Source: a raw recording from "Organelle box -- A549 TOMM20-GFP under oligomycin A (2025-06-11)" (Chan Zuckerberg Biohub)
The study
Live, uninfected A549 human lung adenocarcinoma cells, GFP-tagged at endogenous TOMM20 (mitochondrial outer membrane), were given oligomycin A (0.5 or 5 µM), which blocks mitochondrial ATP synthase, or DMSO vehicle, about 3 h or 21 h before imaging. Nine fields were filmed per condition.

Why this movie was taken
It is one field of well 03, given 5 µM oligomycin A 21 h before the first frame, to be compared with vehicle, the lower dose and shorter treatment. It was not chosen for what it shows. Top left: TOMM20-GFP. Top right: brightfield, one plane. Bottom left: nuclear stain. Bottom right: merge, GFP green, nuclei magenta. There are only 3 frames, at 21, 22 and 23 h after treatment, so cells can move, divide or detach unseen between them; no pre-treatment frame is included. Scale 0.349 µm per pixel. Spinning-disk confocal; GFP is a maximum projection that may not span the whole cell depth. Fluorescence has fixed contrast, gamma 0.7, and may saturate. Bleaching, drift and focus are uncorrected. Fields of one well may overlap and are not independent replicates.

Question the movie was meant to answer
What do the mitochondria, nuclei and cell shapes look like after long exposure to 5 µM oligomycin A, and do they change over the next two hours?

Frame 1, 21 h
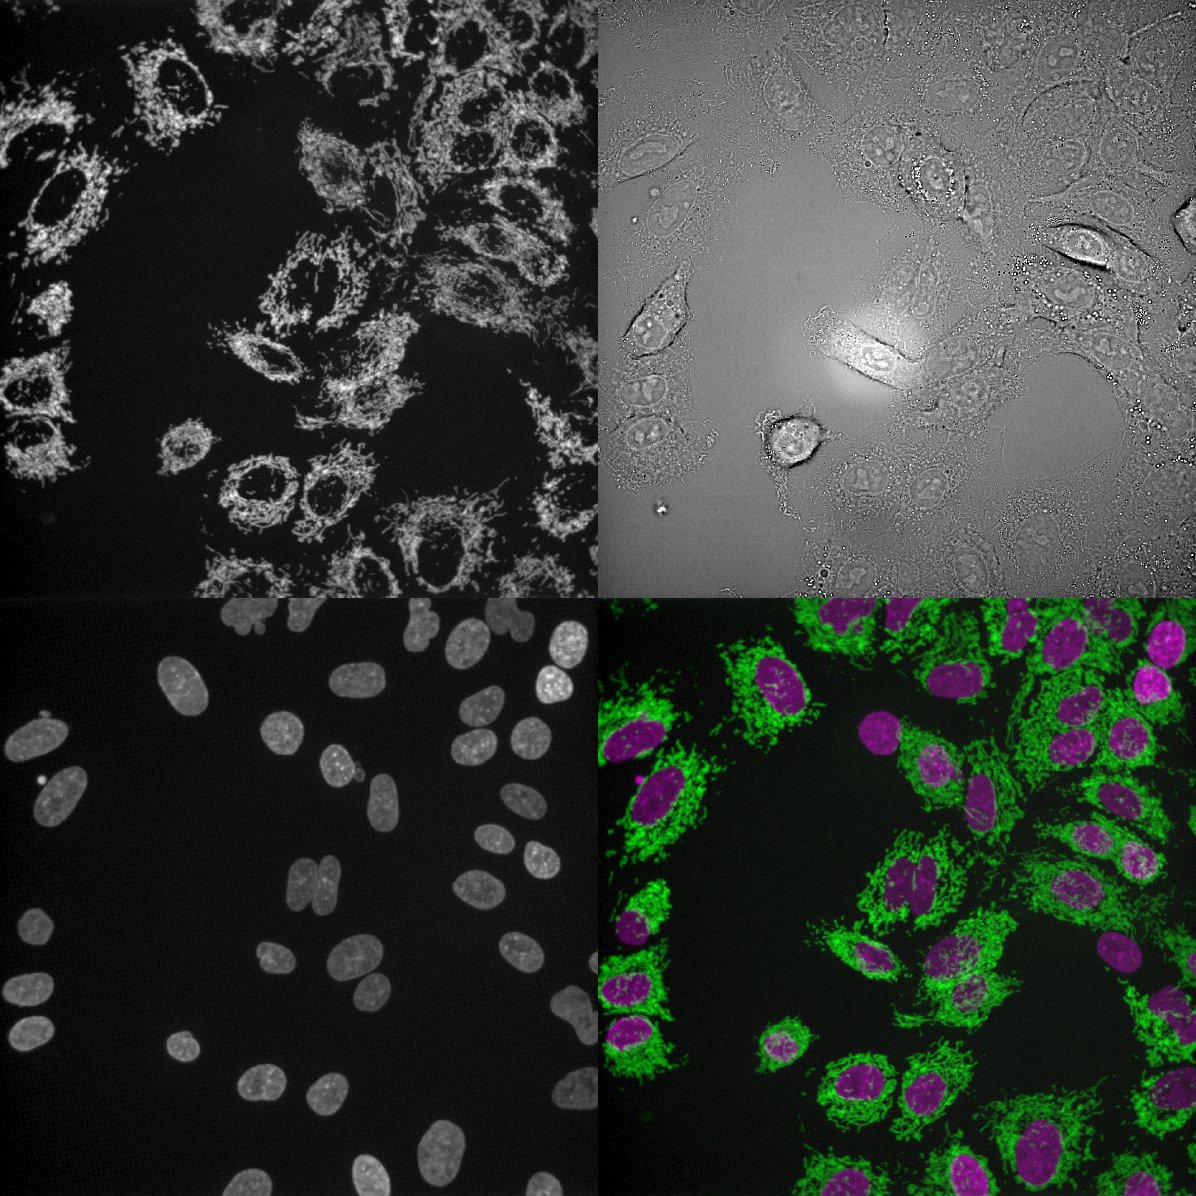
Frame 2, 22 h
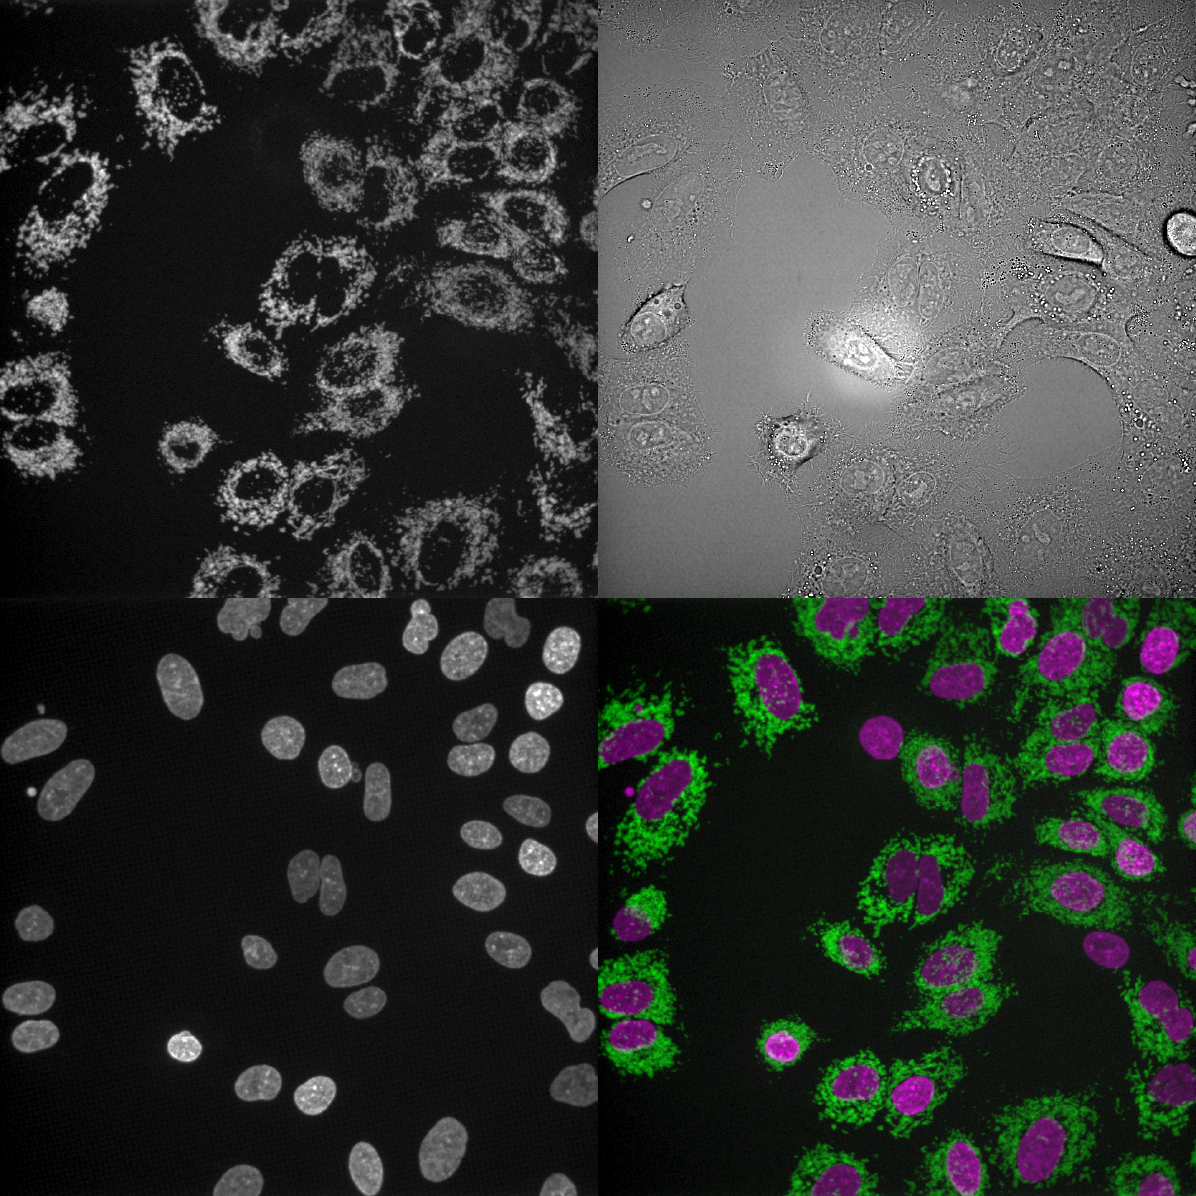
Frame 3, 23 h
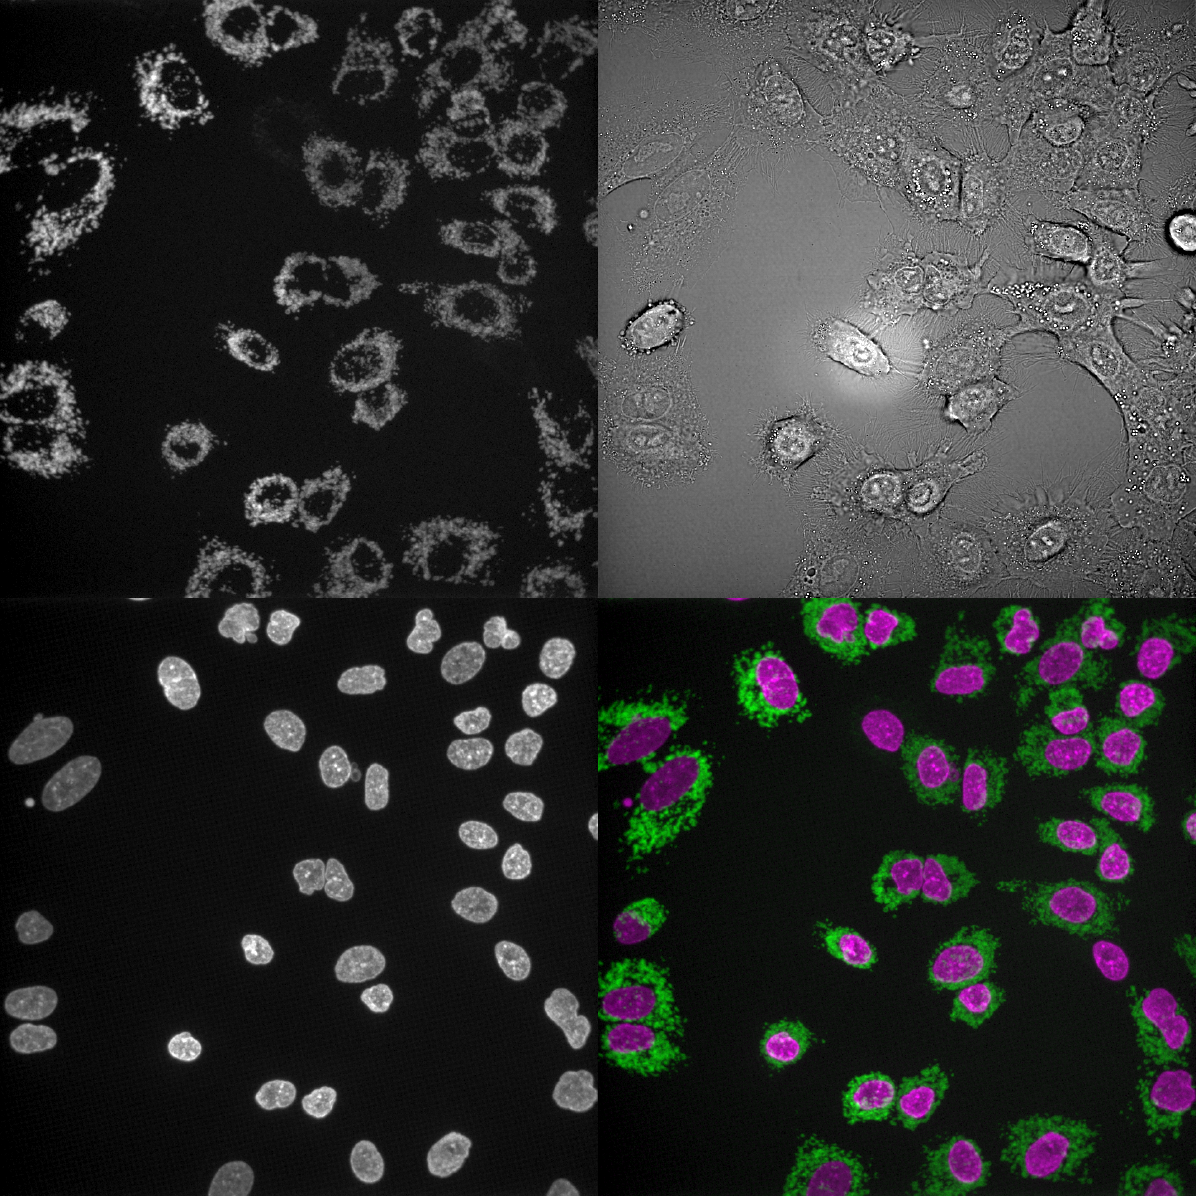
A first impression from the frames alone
A spatially coherent group of cells is spared: nuclear dye stays low and TOMM20-GFP stays bright, whatever the cell's shape. At 21 h these nuclei stain much like the others. By 23 h nearly every nucleus further in has brightened, while all five on this side stay pale. Their TOMM20 signal also stays stronger than in the centre and right. Four remain spread and one rounds up, so the sparing follows location (or a shared clone) better than cell shape. Nuclei on the opposite edge do brighten, so a simple symmetric edge fall-off does not explain it. One economical guess is that these cells received less light: less bleaching, less dye entry and less retraction would then go together. Alternatives are a related clone with stronger dye efflux, lower local density, or uneven medium or dye. If light dose is the cause, this side is an internal low-dose control and points to imaging as the shared stress seen in vehicle.

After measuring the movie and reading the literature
Edge cells probably escaped double imaging
Five cells at the left edge kept pale nuclei and lost less GFP, most likely partly because they lie far from a strip photographed twice each hour by two overlapping fields, although light dose was not measured and does not fully account for the pale nuclei.

First, what could not be tested: there is no laser flat field, acquisition log or unexposed control, and only one overlapping field could be compared. Light dose is therefore inferred.

The left-edge cells do differ. None of 5 gained nuclear dye above 1.3-fold between 21 and 23 h, against 19 of 23 in the right part of the field. Four of 5 kept at least 0.64 of their TOMM20-GFP; the contracted cell kept 0.45; the right-side median was 0.48. Two pairs stayed spread and one cell rounded (by eye).

A plain technical fact offers the best account. Field 000002 re-images the right 43% of this field (nuclear correlation 0.97), so cells there are photographed at least twice per time point. In 77 unique cells, 17 of 23 inside the shared strip fell below 0.6 of starting GFP, against 17 of 54 outside. GFP retention forms a valley, from about 0.75 at far left to 0.48 in the strip and 0.78 at far right. Summing light from both fields fits better than each cell's own field, a linear trend or a constant (AIC -237 vs -200, -202, -196). This also explains why the right edge is not spared. The first reader's guess of less light is thus supported for GFP, but the overlap was not identified.

Several measurements cut against a complete explanation. One beam centred on the main field fits almost as well in interior cells (AIC -197 vs -201). The valley's centre (421 px, 95% 355-469) just misses the strip's (470). Dye behaves less simply: 35 of 54 cells outside the strip gained it too, and 5 of the 12 outermost cells in 000002 did. At equal GFP retention, 3 of 4 cells just inside the left group gained dye while 0 of 5 in the group did (p=0.048). Within the strip GFP loss and dye gain are unrelated (rho -0.03), and dye has a vertical trend that GFP lacks. So the shared cause of bleaching, dye entry and retraction is untested; a separate near-UV beam shape, uneven dye or a clonal difference could contribute.

Oligomycin is not needed: one vehicle field lost as much GFP and gained more dye in 34 cells, though another kept 0.94 of its GFP in 15 cells. Projection, focus change and retraction may affect the sizes of these changes.

The record warns of overlap and bleaching but reports neither effect. PhotoFiTT, the nearest paper opened, deliberately avoided overlapping exposed areas. What remains is a useful warning about this dataset: compare late GFP and dye changes only among cells with similar exposure. It is probably an imaging artefact, not protection by the cells' biology.

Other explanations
1. One field's illumination fall-off, with main's exposure dominating: about 12%. For: single beam on main fits almost as well in interior cells. Against: main's right edge loses as much GFP as its middle, while its left edge does not; mean GFP profile falls only about 10% at both edges.
2. Clone or dye-efflux difference: about 3% for GFP, about 15% for the sharper dye boundary on the left. For: dye differs from neighbours at equal GFP retention. Against: starting dye is equal, and cells on the far side of 000002 also keep GFP. Not directly tested.
3. Low density: about 3%. Against: the outer side of 000002 is crowded yet keeps GFP.
4. Uneven medium, drug or dye: about 5%. Against: GFP loss forms a valley near the overlap; this does not exclude uneven dye as a contributor to the vertical dye trend.
5. Uneven oligomycin response: about 2%. Against: vehicle field 04_001001 (3 h) has comparable GFP loss (median 0.44 kept) and dye gain (2.57-fold) in 34 cells. But vehicle 01_001002 kept 0.94 of GFP in 15 cells, so vehicle fields vary.

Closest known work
Nearest opened: PMC12738901 (PhotoFiTT; passages read). Same: dose- and wavelength-dependent phototoxicity, near-UV worst; fields chosen "ensuring that exposed areas would not overlap". Differs: controlled single exposures in CHO/HeLa, no GFP-loss or Hoechst map. Left as new: only the documentation of this overlap and its GFP-loss valley in this archive.
PMC8718804 (passages read): blue light reduces PC3 motility; effects attributed to intensity more than dose; no overlap.
PMC11468280 (passages read): Hoechst imaging at 4x; phototoxicity at higher magnification not excluded; no spatial dye gain.
PMC11567556 (passages read): light dose in organoids; no overlap.
PMC7948979 (not opened, abstract): Ca2+-driven Hoechst 33258 uptake, a possible dye-entry route.
PMC5504007 (not opened, abstract): stitching of time-lapse tiles.

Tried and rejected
Other overlaps among the four same-well fields: none convincing (other nuclear peaks 0.46-0.60 with inconsistent GFP shifts); the edge-strip test did recover the known overlap at 0.98.
First dose fit counted shared cells twice; replaced by unique cells.
Acquisition order from same-cell GFP (main/000002 ratio 1.09 falling to 0.72 across the strip): ambiguous, since fall-off and bleaching mix. Background is darker at the left (6 vs 24-30), not explained, so locally weaker illumination there is not excluded.
Projection and excerpting: the GFP maximum projection, focus change and cell retraction can alter integrated GFP and dye concentration; nuclear shrinkage contributes to mean dye gain, though integrated dye also rose in most right-side nuclei. Gamma 0.7 was inverted; fixed contrast cannot create a left-right difference in ratios, but saturation could compress bright nuclei. Three hourly frames of four acquisitions hide earlier exposure.
Folders other8/other9 were already on disk with identity inferred; computed in a check but not used as evidence. 01_001002 had only 15 tracked cells and no significant trends.

